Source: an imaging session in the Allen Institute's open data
# Strong gratings quieten most inhibitory cells in a resting mouse's visual cortex, and can set them beating at 4 to 5 Hz

A stronger image might be expected to recruit more inhibitory neurons in visual cortex. In the upper layers of this mouse's primary visual cortex (V1), the opposite happened. Two thirds of the inhibitory cells were more active in front of a blank grey screen than in front of high-contrast moving stripes. About one in five was driven by the stripes, and most of those lay deep.

Single trials showed something that averages almost erase. When the mouse sat still, a grating often tipped the whole inhibitory network into a second or so of synchronous beating at 4 to 5 Hz. The beat quickened as contrast rose, although the stripes moved no faster, and it was absent when the mouse ran.

## The circuit and the experiment

Cortical inhibition comes from several families of interneurons. Parvalbumin (PV) cells inhibit the cell bodies of excitatory neurons. Somatostatin (SST) cells inhibit dendrites and also other interneurons. VIP cells mainly inhibit SST cells, and further families populate layer 1. Because interneurons inhibit each other, a stimulus that excites one family can silence another.

Here the calcium indicator jGCaMP8s was targeted to all inhibitory neurons of one adult female mouse, so the families were seen together but could not be named. Eight planes, 40 to 341 µm deep, spanned roughly layer 1 to the top of layer 4 and held 465 cell bodies. The neuropil, the mesh of fibres between the cells, was inhibitory too and gives a pooled measure of the network. Each plane was imaged 10.7 times a second. The planes were visited in staggered pairs, so activity shared among them was sampled about 43 times a second.

The session belongs to a learning study, but the mouse had no task. For an hour it watched 1,092 drifting gratings in eight directions, each lasting 2 s and followed by 1 s of grey. Two blocks varied contrast from 5 to 80% at a drift rate of 1 Hz. Two varied drift rate from 1 to 15 Hz at 80% contrast. Six minutes of grey divided the session in half, and 28 gratings were omitted along the way. The stimulus log ran 20 s early and named gratings only by number, so their timing and their match to the listed settings were inferred from the cells' responses.

The mouse was still on 874 trials and ran, mostly slowly, on 84. Numbers refer to still trials unless running is mentioned. Activity is fluorescence, corrected for stray light from the neuropil, as a percentage above each cell's low baseline, and differences are in percentage points. Zero does not necessarily mean silence.

## 1. Gratings set off a rhythm shared across the upper layers

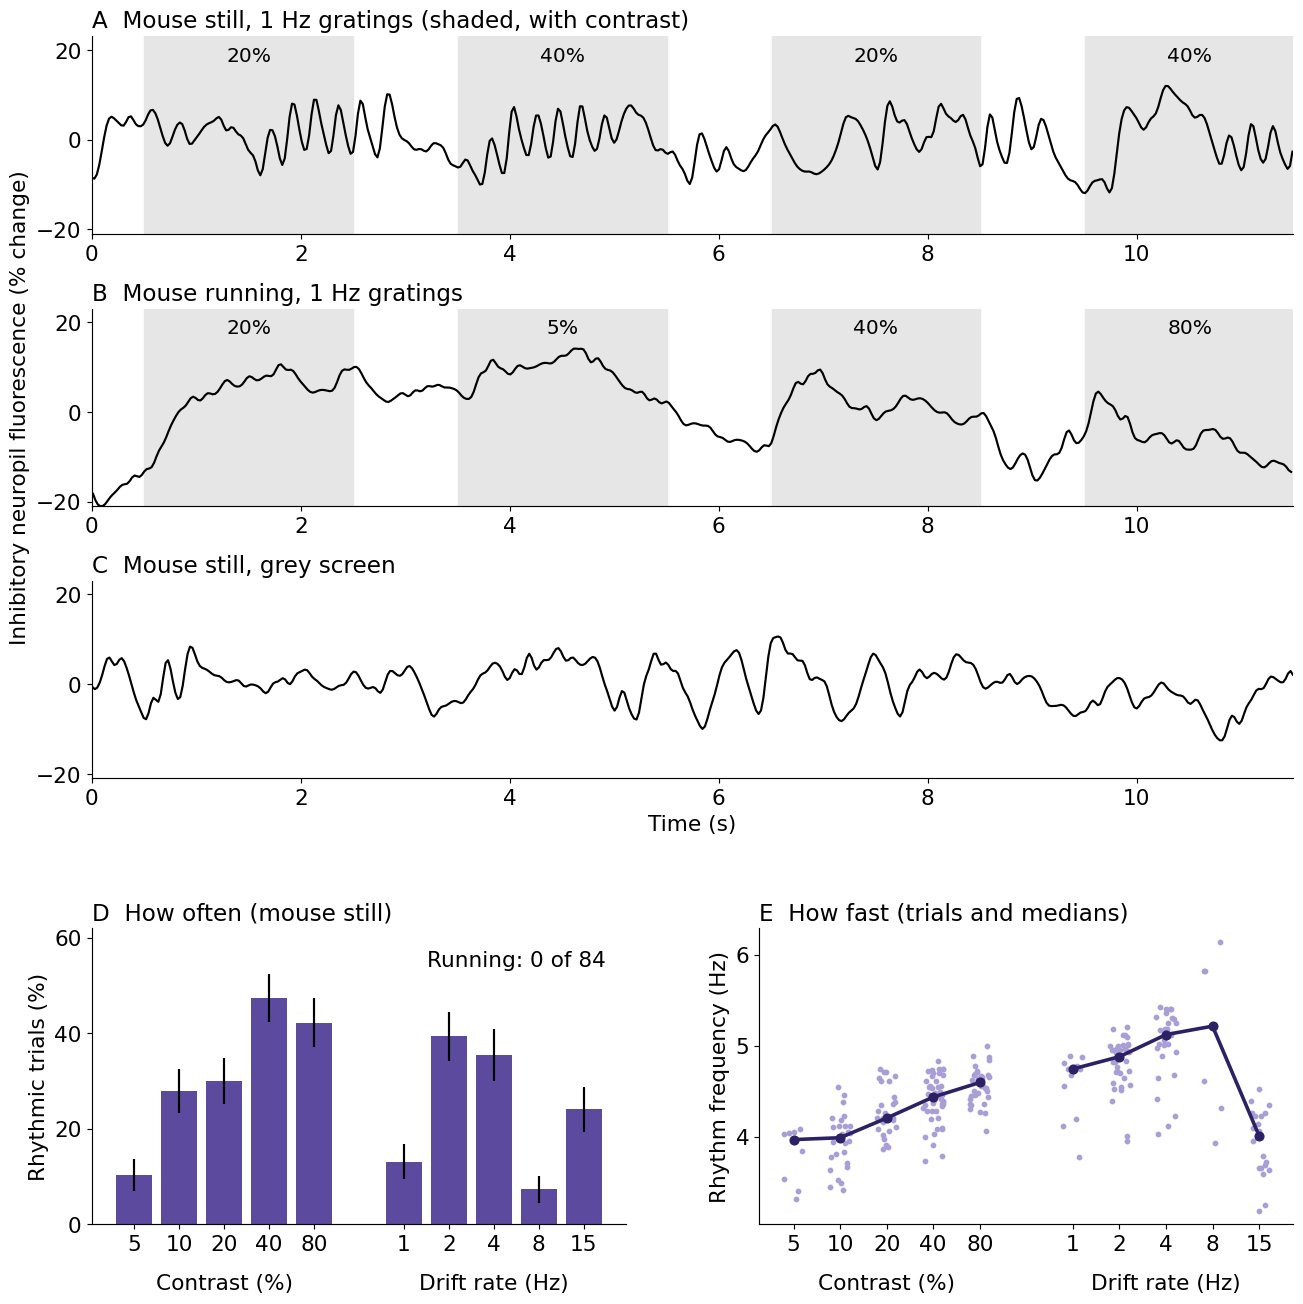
The inhibitory neuropil broke into 385 bouts of rhythm, counting runs of at least four large peaks (panel A). A typical bout had five peaks, lasted 1.0 s, beat at 4.5 Hz and swung the neuropil's fluorescence by about 10%. Bouts typically began about 1 s into a 1 Hz grating of 40 to 80% contrast, well after the first visual response, but only 0.3 s into a grating of 4 Hz or faster. Nearly all had ended within 0.6 s of its disappearance.

The rhythm needed both a stimulus and a resting animal. It filled at least half of the sustained response on 28% of still trials and on none of the 84 running trials (panel B). No bout occurred in the six minutes of grey, when the network showed slower, irregular waves instead (panel C). Nor did it fill any of the 21 omissions during which the mouse was still.

Cell bodies took part. In 400 of the 465 cells the absolute swing was larger than in the surrounding neuropil, so stray light from nearby fibres cannot account for all of it. With that light removed, nine in ten cells peaked within a window of about 40 ms, in a cycle of 220 ms. Brain movement is an unlikely source, because the cells brightened together and the rhythm vanished when the animal moved most.

The middle depths led slightly. In both halves of the session the neuropil peaked first at 212 µm, about 15 ms earlier than at 40 µm and 5 ms earlier than at 341 µm. That is not the order expected of a volley spreading upward from layer 4, where thalamic input is densest, although differences in calcium handling between layers could produce lags this small.

Similar rhythms are known from electrical recordings. Visually evoked 3 to 5 Hz oscillations reduce the responsiveness of V1 neurons (Einstein and colleagues, 2017). They may arise in the loop between thalamus and cortex (Nestvogel and McCormick, 2022), and 5 Hz oscillations appear once a stimulus has become familiar (Gao and colleagues, 2021). This may be the same phenomenon seen from the inhibitory side, although Einstein and colleagues found their rhythm about as often at high arousal as at low.

## 2. The stimulus sets the tempo, but the beat does not follow the stripes

With drift fixed at 1 Hz, the rhythm's median frequency rose from 4.0 Hz at 10% contrast to 4.2, 4.4 and 4.6 Hz over three successive doublings (panel E; rank correlation 0.64 across 146 rhythmic trials). Its size hardly changed. Faster drift raised the frequency further, to 4.9 Hz for 2 Hz gratings and 5.1 Hz for 4 Hz gratings. At 15 Hz it fell back to 4.0 Hz, the rate seen with faint gratings. These trends appeared in both halves of the session. Gratings drifting at 8 Hz left only a weak beat, at 5 to 6 Hz.

The rhythm was therefore generated within the visual system. Even a 4 Hz grating, close to its natural frequency, failed to pull it to 4 Hz.

The chance of a sustained rhythm obeyed different rules (panel D). It rose from 10% of trials at the lowest contrast to 47% at 40% contrast, and was only 7% for 8 Hz gratings. One axis of motion, probably up and down, evoked the rhythm on 52% of trials, against 29% for the other axes, among the gratings of middling speed and clear contrast.

A plausible mechanism is a circuit that fires a volley, falls quiet and fires again once it has recovered. Stronger steady input would shorten the pause without enlarging the volley, and sufficiently strong input might prevent the pause altogether. This is a guess, since neither thalamus nor excitatory cells were recorded.

## 3. Two thirds of the interneurons are suppressed by strong gratings

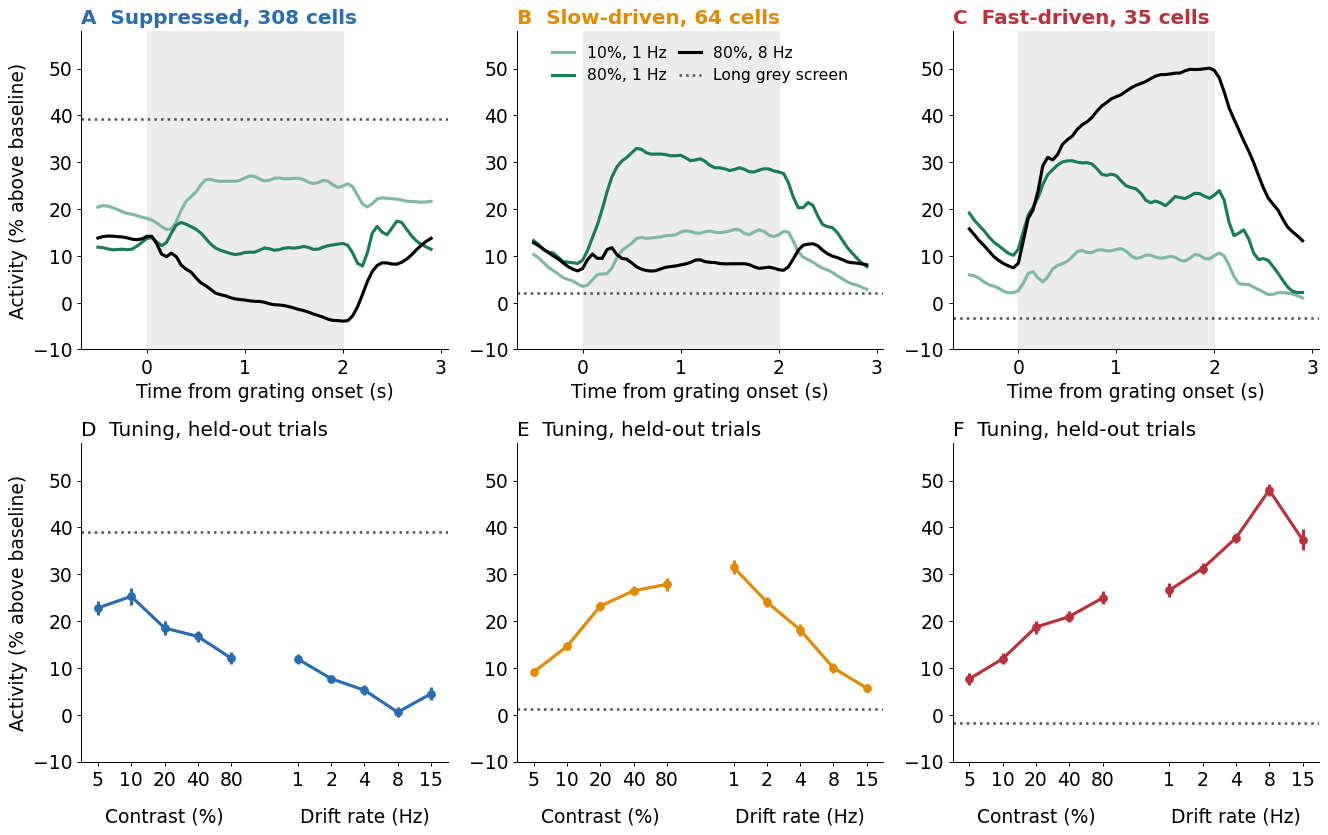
Of the 465 cells, 308 (66%) were less active during high-contrast gratings, taking all drift rates together, than during either the long grey period or the omissions. Another 99 were driven above grey, and 58 fitted neither description. Separate halves of the trials put 91% of cells in the same group. The groups are convenient divisions and need not be distinct cell types.

The suppressed cells averaged 39% above baseline on the long grey screen (panels A and D), sinking from about 50% after a spell of movement to 30% in the last minute. Faint gratings suppressed them little, if at all. Their 26% at 10% contrast was close to their level during omissions in the same blocks. At 80% contrast they fell to 12%. Speed deepened the suppression, down to 0% at 8 Hz, with a slight release to 5% at 15 Hz. For 217 of the 308 cells, 8 Hz was the most suppressive drift rate.

Alertness probably raised the long grey level, but randomly interleaved gratings show the suppression without that comparison. Raising contrast from 5–10% to 80% significantly lowered activity in 300 cells and raised it in 63. Raising drift from 1 to 8 Hz lowered it in 322 and raised it in 43. Removing the neuropil's contribution did not create the suppression, which was even more widespread in uncorrected fluorescence.

High-contrast gratings are known to suppress VIP cells, while SST cells prefer them (Millman and colleagues, 2020). The surprise here is the extent. VIP cells make up only about a fifth of upper-layer interneurons, so other families, probably including PV and layer 1 cells, must be suppressed as well.

This differs from a survey of molecularly identified interneurons, in which gratings predominantly excited every family but one (Bugeon and colleagues, 2022). That study used half-second gratings up to 60° wide and measured responses against the gaps between them. The reference matters, because here too a strong 1 Hz grating raised as many cells as it lowered, about 175 each, when compared with the gap just before it. The gratings here also probably filled the screen, which could engage suppression from the visual surround and withdraw local excitation from many interneurons at once.

## 4. The driven minority lies deeper and divides by speed

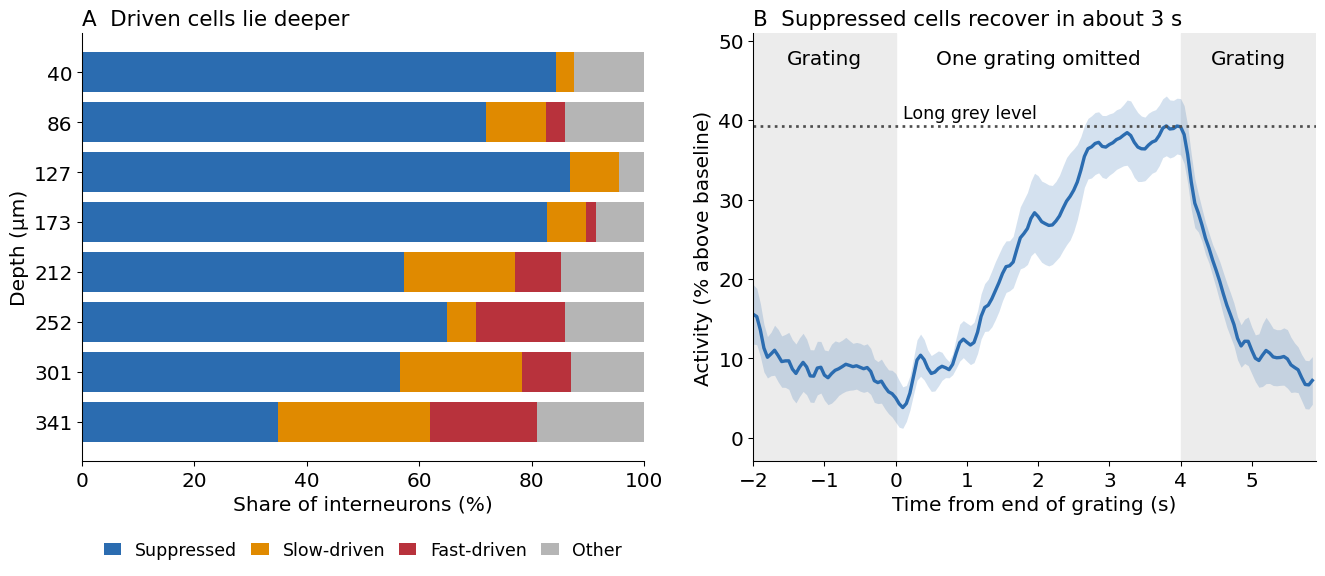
Above 200 µm, 81% of interneurons were suppressed and 9% were driven. Below it, 53% were suppressed and 32% driven. Only in the deepest plane did driven cells outnumber suppressed ones, by 29 to 22 (panel A).

Driven cells grew more active with contrast but disagreed about speed. The 64 slow-driven cells rose from 2% on grey to 30% at 1 Hz, and barely responded at 15 Hz (5%). The 35 fast-driven cells rose from −3% on grey to 25% at 1 Hz and 45% at 8 Hz. Of those 35, 32 lay below 200 µm. Their excitation at 8 Hz was visible in uncorrected fluorescence in 29 cells, but their preference for 8 Hz over 1 Hz was visible in only 16, because the surrounding neuropil dimmed as they brightened.

The average tuning of the fast-driven cells mirrors that of the suppressed majority, down to the reversal between 8 and 15 Hz. They could be SST cells, or deep PV cells with strong thalamic input, that silence the others. Trial-to-trial fluctuations give this idea little support. At 15 Hz, trials with more fast-driven activity had less activity in the suppressed cells (correlation −0.63). At 8 Hz, where the suppression was deepest, there was no relation (−0.02), and neither correlation was negative before neuropil correction. A shared input acting oppositely on the two groups remains just as plausible.

## 5. Excitation arrives in tenths of a second, and suppression lingers for seconds

Slow-driven cells reached half their peak 0.14 s after the onset of an 80% grating, and took 0.38 s at 10% contrast. For 8 Hz gratings, the fast-driven cells were halfway up at 0.26 s and the suppressed cells halfway down at 0.52 s. That order suits one group inhibiting the other, but calcium signals fall more slowly than they rise, which could produce it too.

Adaptation depended on the stimulus. Between the early and late parts of a 1 Hz grating, the fast-driven cells' response faded from 19 to 12 points. During an 8 Hz grating the same cells built up from 29 to 42 points. The facilitating synapses that SST cells are known to receive could produce such a build-up, as could accumulating calcium.

The omissions revealed how long suppression lasts (panel B above). On nine omissions among high-contrast gratings, the suppressed cells had reached only 12% one second after the previous grating ended. They reached 28% at two seconds and 37% at three, close to their average on the long grey screen. Even during ordinary sequences, they were 11 to 12 points lower just before a grating if the previous one had been strong rather than faint. They were still 5 points lower at its end.

One second of grey is thus no rest for this circuit. Against that short gap, a 5% grating seemed to excite 317 cells, but the suppressed cells rose by 5 points when nothing was shown and by only 7 when it was. Some excitation by faint gratings is real, since 68 cells were more active at 10% contrast than at 5%, and only three were less active. The slow recovery may reflect adaptation in the excitatory input or long-lasting inhibition, and part of the climb during omissions could be a response to the missing grating itself. The recording cannot separate these.

## 6. Running and rhythm favour different interneurons

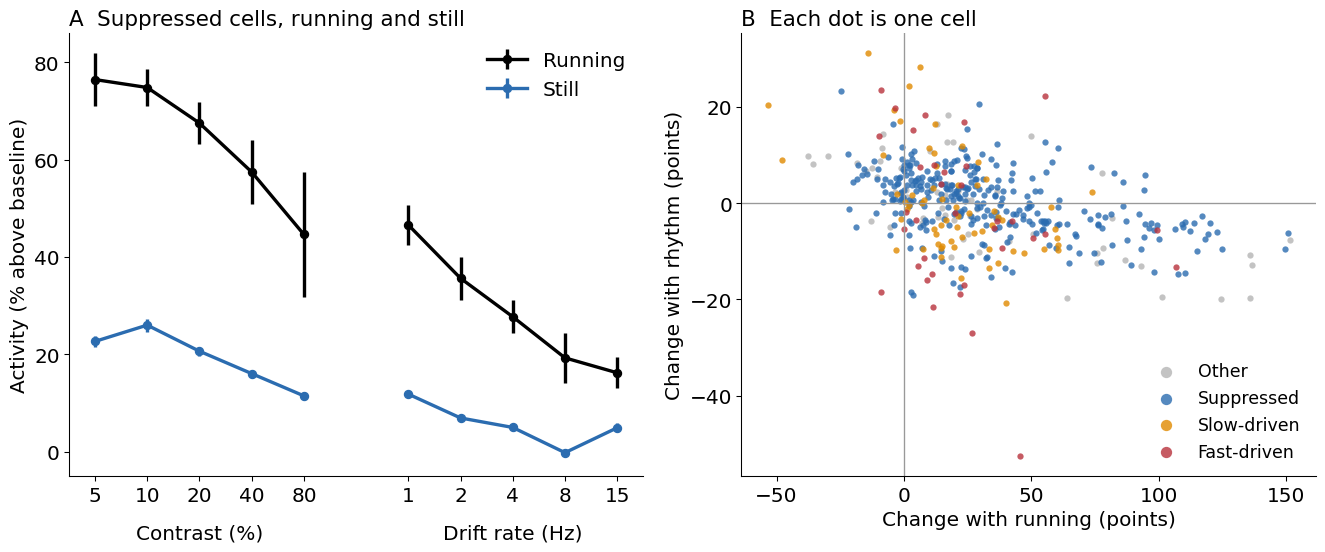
For matched gratings, running raised activity in 352 cells (76%) and lowered it in 40, although only about half of those decreases showed in uncorrected fluorescence. Running did not abolish the suppression (panel A). In the running mouse, the suppressed cells fell from about 75% during faint gratings to 16% during the fastest ones. Visual suppression is therefore neither a product of drowsiness nor of the rhythm. Running lifts these cells, and a strong stimulus pushes them down from wherever they stand.

The rhythm left average activity almost unchanged but altered which cells supplied it. Compared with other still trials of the same grating, rhythmic trials raised 175 cells and lowered 176, typically by 7 points each way. Each cell's preference was stable between the halves of the session (correlation 0.90). Cells that gained most from running tended to lose during the rhythm (panel B; rank correlation −0.45). Of the 40 cells lowered by running, 32 gained during the rhythm and two lost.

This resembles the axis described by Bugeon and colleagues, along which most PV cells favour resting, oscillatory states while VIP and most layer 1 types favour running. Differing sensitivity to neuromodulators such as acetylcholine is a possible basis. Here the division ran through the suppressed and the driven groups alike, so a cell's visual response said little about the state it preferred.

## 7. Almost no cell ignores the screen, and tuning holds for the hour

Activity depended on which grating was shown in 450 of the 465 cells. Only two showed no stimulus dependence at all. Entirely silent cells may have escaped detection.

Direction of motion affected 80% of cells, but to very different degrees. For a given contrast and speed, it explained a median 23% of trial-to-trial variation in slow-driven cells, 13% in fast-driven cells and 4% in suppressed cells. The suppression thus depends only weakly on direction, as expected if it pools many differently tuned neurons. The population identified which of eight directions was shown on 98% of held-out trials of clear, moderately paced gratings, and even the small biases of the suppressed cells alone sufficed on 91%. The rhythm barely disturbed the whole population's accuracy, with 96% correct on rhythmic trials and 99% on trials free of it.

Each cell's profile across contrasts and speeds was nearly the same in the two half-hours (median correlation 0.93).

The rhythm was less constant. It occupied 39% of still trials in the first block and 23 to 26% in the later three, so it did not grow with exposure within this hour. The identical 80%, 1 Hz grating evoked it on 42% of trials when mixed with fainter gratings and on 13% when mixed with faster ones. That looks like an effect of recent history, but it came entirely from the first half-hour (61% against 5%, then 24% against 22%). Unmeasured changes in arousal could equally explain it.

## What this session adds

In this one mouse, a strong grating shifted inhibitory activity away from a large population found at every depth and towards a small, mostly deep one, and the large population needed about three seconds to return. In the running mouse the activity did not beat. In the resting mouse it came in pulses on about a quarter of trials, and contrast and speed set the pulse rate.

The identities of the groups, the connections between them and the source of the rhythm remain conjecture. Pupil size and excitatory activity were not available, and fewer active interneurons need not mean less inhibition relative to excitation. The clearest prediction for later molecular identification of these cells is that the suppressed majority will span several families, while the driven minority will be rich in SST cells.

